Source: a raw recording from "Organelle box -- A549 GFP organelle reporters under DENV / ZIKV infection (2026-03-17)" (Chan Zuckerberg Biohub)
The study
Live human A549 lung adenocarcinoma cells, each well carrying one GFP-tagged organelle marker, were imaged every 6 h on a spinning-disk confocal, either uninfected (two wells) or given dengue or Zika virus.

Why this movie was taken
It is one of 9 fields from the dengue well (C4) with this marker, part of a systematic collection pairing organelle reporters with label-free images; it was not chosen for what it shows. Uninfected fields (wells A4, B4) serve as comparison. Left: GFP-tagged SLC3A2, a plasma membrane marker, as a maximum projection that may not span the whole cell depth (gamma 0.7, fixed contrast, brightest parts can saturate). Right: label-free phase, one plane of the same field. 0.353 µm per pixel. Only 5 frames, at 0, 6, 12, 18 and 24 h after the first; filming began a few hours after virus was added, exact delay and dose not given. No channel reports which cells are infected. Cells can move, divide or detach unseen between frames. No correction for bleaching, drift or focus. Fields of one well may overlap and are not independent replicates.

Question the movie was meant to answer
Over 24 h in a dengue-exposed well, do the SLC3A2 signal, cell shape or cell number change, and if so, how and when?

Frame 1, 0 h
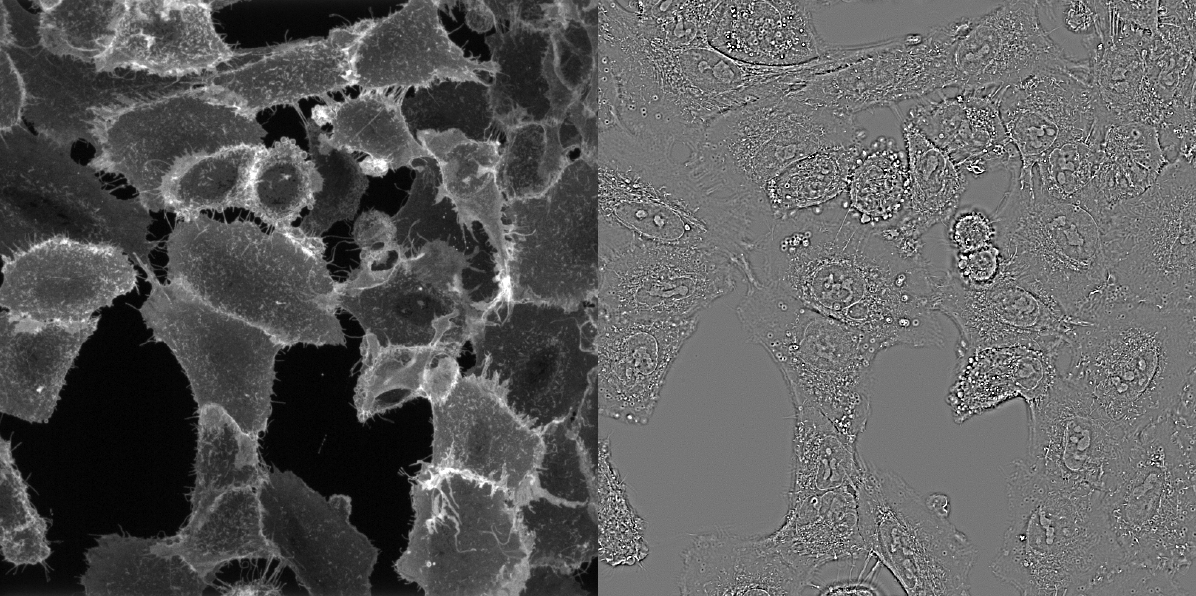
These A549 cells are spread lung carcinoma epithelium, outlined by SLC3A2 (CD98hc). This single-pass glycoprotein pairs with light chains such as LAT1 and xCT, bringing these amino-acid exchangers to the cell surface, and it also binds β-integrins, linking nutrient uptake to adhesion. From other work, dengue enters by endocytosis and replicates on remodelled ER over roughly a day or more, so the film asks whether that burden alters surface protein supply, spreading or survival.

At this point, a few hours after virus was added, most cells are still well attached. They form a patchy, subconfluent sheet with bare gaps, and phase shows flat bodies with clear nuclei and nucleoli. SLC3A2 covers the whole surface, marking fine speckles and short streaks that are probably microvilli or membrane folds, and filopodia or retraction fibres bridging the gaps. Brighter seams where cells meet probably reflect stacked or folded membrane in the projection. Neighbours differ in brightness, perhaps through expression or height, so brightness cannot identify infection.

A few cells are already rounded or coarsely granular, including a compact pair near the centre that could be recent daughters or dying cells. Some stress or turnover therefore precedes any change filmed here, and its cause is unknown.

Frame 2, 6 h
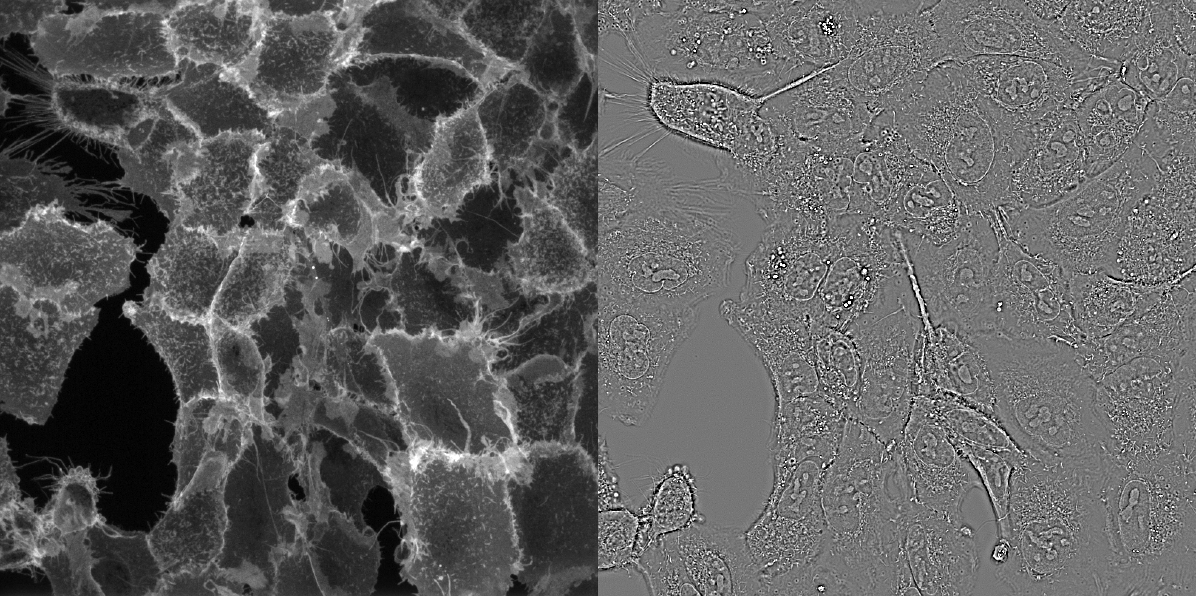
The sheet is closing its central gaps, so over these 6 h the cells behave mainly as motile, spreading epithelium: bare substrate falls from about 20% of the field to under 10%. The middle is now filled by thin, partly overlapping cells, whose ragged lamellae and long fibres lie across their neighbours. In A549 cells this normally comes from Rac- and Arp2/3-driven protrusion.

Two smaller cells sit where one broad cell lay, their nuclei side by side along a straight seam. Coarse vesicles flanked the broad cell's nucleus and now lie to either side of the pair, so these are probably its daughters, although the division went unfilmed. Immigration could add to the crowding elsewhere.

Movement is not all inward: toward the upper left, new gap has opened, edged by fans of straight fibres. These are probably retraction fibres, left attached as the cells pulled back, and a compact cell there still trails a long tail.

The rounded central pair is gone, either respread or detached. SLC3A2 remains at the surface without obvious loss or internal build-up, and the cells' uneven brightness persists. Uninfected fields also lose bare area over this interval, so nothing here points specifically to dengue.

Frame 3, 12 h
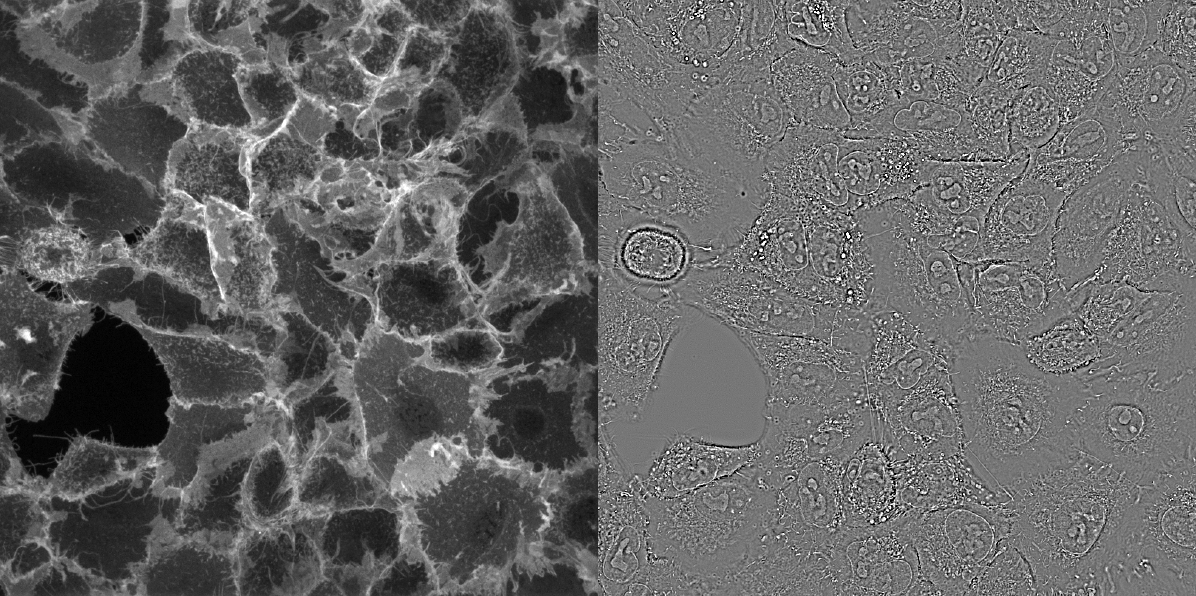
The cells have nearly completed the sheet, so spreading and crowding still outweigh loss. The upper-left gap that opened by 6 h is covered again, making that retraction a local, reversible movement. The large gap beside it has shrunk to an enclosed hole. A thin cell now bridges its top, and another lies along its lower edge, where a compact cell sat before. The hole's smooth, inward-curved margins, with only short filopodia, suggest edges under actomyosin tension between adhesions, advancing as lamellae extend.

One cell above the hole has rounded up, is bright-rimmed in phase and still tethered by fibres. Its SLC3A2 shows a dense microvillus-like coat, as expected when a rounding cell folds up its surplus membrane. Mitosis is plausible, but no chromosomes are resolved, and early death could look similar.

Flat cells look dark beside their brighter contacts, but the SLC3A2 signal over cell bodies has not fallen; its median is slightly higher than at 6 h and the fine speckle is little changed. The contrast therefore comes from contacts and overlaps gaining membrane, not from cells losing the protein. The marker still outlines cells, with no widespread rounding or detachment attributable to dengue.

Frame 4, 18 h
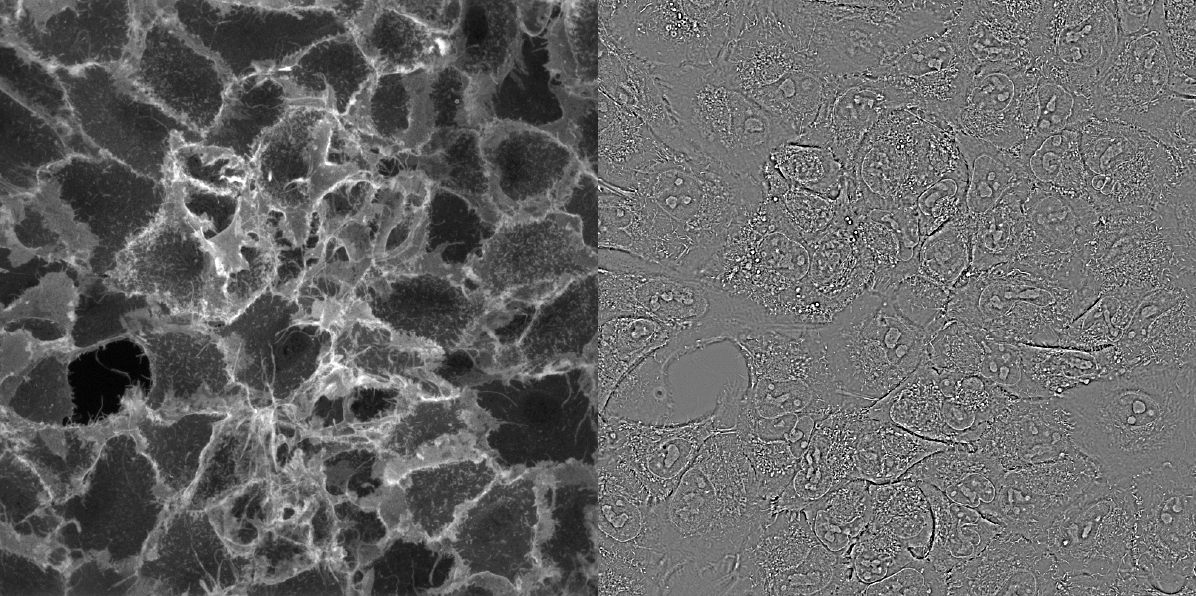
The cells are now crowding as well as spreading: the remaining hole has shrunk to well under half its 12 h area, and the centre is becoming a layered mass. A very thin lamella covers the hole's left side, nearly featureless in phase but clearly coated with SLC3A2, as expected of organelle-poor leading cytoplasm. The smooth, concave upper edge still suggests actomyosin tension.

The rounded cell above the hole is gone, and flat cells with intact nuclei lie around its position. This favours completed division and respreading over death, though departure and replacement went unfilmed.

In the centre, sheets with scalloped edges lie over neighbours, joined by many fibres, and phase shows sharp ridges between cells. SLC3A2 is brighter there, probably because membranes stack and fold, not because each cell makes more; this also argues against uniform loss or bleaching. Some central cells look coarsely granular, perhaps from crowding, stress or infection. Most cells remain attached, with no clear dengue-specific damage.

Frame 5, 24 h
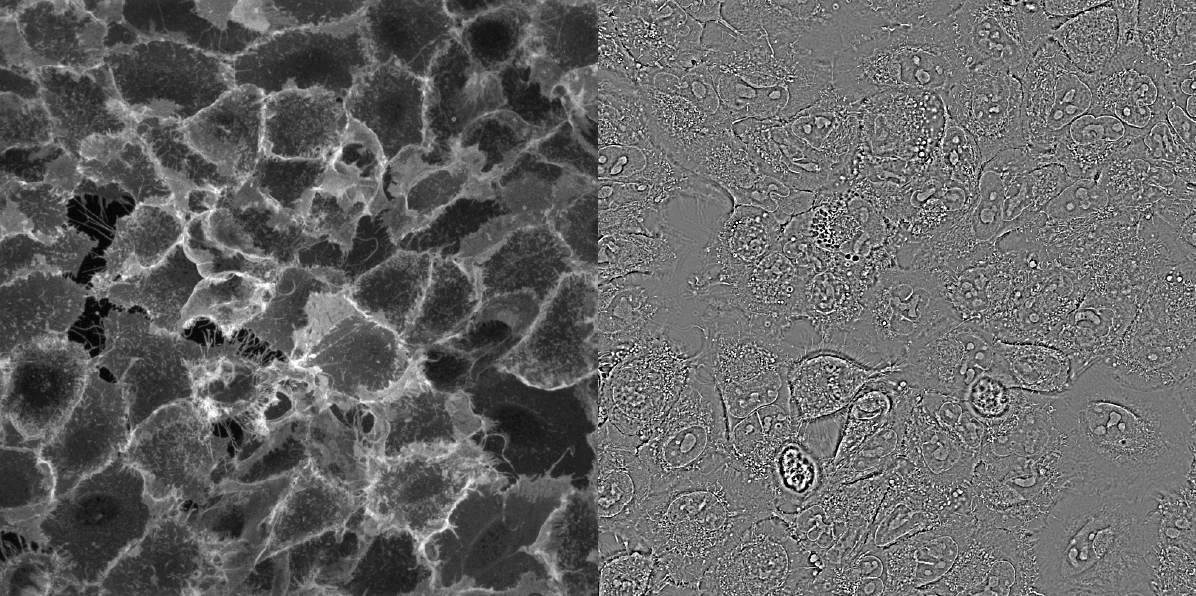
The sheet is redistributing rather than filling in further: the hole that was shrinking at 18 h is now covered, but gaps have opened above it and toward the centre, so about 1% of the field is bare at both times. Straight fibres span the left gaps and a comb of fibres lines the central one, suggesting that contractile cells pulled back while their adhesions held. The central layered mass has loosened into broader, more separate cells with fewer scalloped overlaps, so that crowding was partly reversible.

Phase now shows two compact, coarsely textured bodies about the size of a nucleus. They are probably dying cells or remnants, though mitotic rounding is not excluded, and neither has a clear matching SLC3A2-bright ring. A few central cells also carry prominent vesicles, which could reflect stress, although an uninfected field contains such a cell too.

SLC3A2 still coats most cells, but its rise has stopped. The signal over cell bodies falls by about 5%, across the field as well as in the loosened centre, so less stacking may not be the whole reason. In four uninfected fields it climbs by roughly 8–26% over the same 6 h. Reduced supply to the surface, sparser layering or a well-to-well difference could each explain that. There is no widespread death, and without an infection marker neither change can be pinned on dengue.

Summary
A549 cells attach to the substrate, spread lamellae and pull on each other, while SLC3A2 (CD98hc), known to carry amino-acid transporters and support integrin signalling (PMC10562705), coats their surface. At 0 h these cells formed a patchy sheet, about 20% bare, and a few were compact, blebbed or granular. By 6 h they had filled the centre, one broad cell had probably become two, and one area at the upper left had retracted onto long fibres. By 12 h that area was covered again and one large hole remained, beside a rounded cell. By 18 h the hole was under a third of that size, the rounded cell was gone, and the centre was crowded with overlapping lamellae. By 24 h the centre had loosened and small fibre-lined gaps lay near the former hole; some may be the hole displaced rather than new openings. Visible nuclei roughly doubled, probably through division plus immigration. SLC3A2 stayed at the surface; contacts and overlaps brightened to 18 h while cell bodies kept their speckle.

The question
The movie answers partly. Cell shape and arrangement clearly change: spreading and gap closure from 0 to 12 h, layering at 18 h, partial loosening at 24 h. Cell number rises, from about 36 visible nuclei to about 70 by eye, mostly before 18 h, though no division was caught in progress. SLC3A2 does not dim early: its median over cell bodies rises by about 15% to 18 h, then slips about 5% by 24 h. Widespread death or detachment is absent, with only isolated compact cells or bodies.

Uninfected fields also close gaps and become layered, so those changes need no virus. The late SLC3A2 trend differs: in the four uninfected fields examined, body signal rises from 18 to 24 h (8–26%), while it falls about 5–6% here and in a second field of the dengue well. That is a lead, not proof. There is only one dengue well, the fields differ in density, and infected cells are unidentified.

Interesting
1. Neighbours crawl over one another, most at 18 h, instead of stopping at contact. Uninfected fields do the same and the two most crowded remain heavily layered at 24 h, so overlap is probably ordinary for these cells, through weak contact inhibition or immature junctions. What differs here is the loosening at 24 h. Z-stacks with an E-cadherin label, at matched density, would test whether infection alters it.

2. Some very broad cells are dim for SLC3A2, with granules gathered round the nucleus and a smooth periphery, notably on the right late in the film. Comparably dim broad cells are present at 0 h, and broad dim cells also occur in an uninfected field, so they are probably low-expressing or thinly spread, perhaps senescent or polyploid, rather than made by infection. DNA content, senescence-associated β-galactosidase and dengue NS3 or dsRNA staining would separate these.

3. At 24 h, two compact phase bodies lack a clear matching SLC3A2 ring, unlike the rounded cell at 12 h. The other dengue-well field also gains a few dense bodies at 24 h; uninfected fields have occasional refractile or blebbing cells, some from the start. They may be dying cells that lost surface protein, remnants, or cells above the projected depth, and a link to late infection is only a guess. Deeper stacks, annexin V and a DNA dye, with frames every few minutes, would decide.

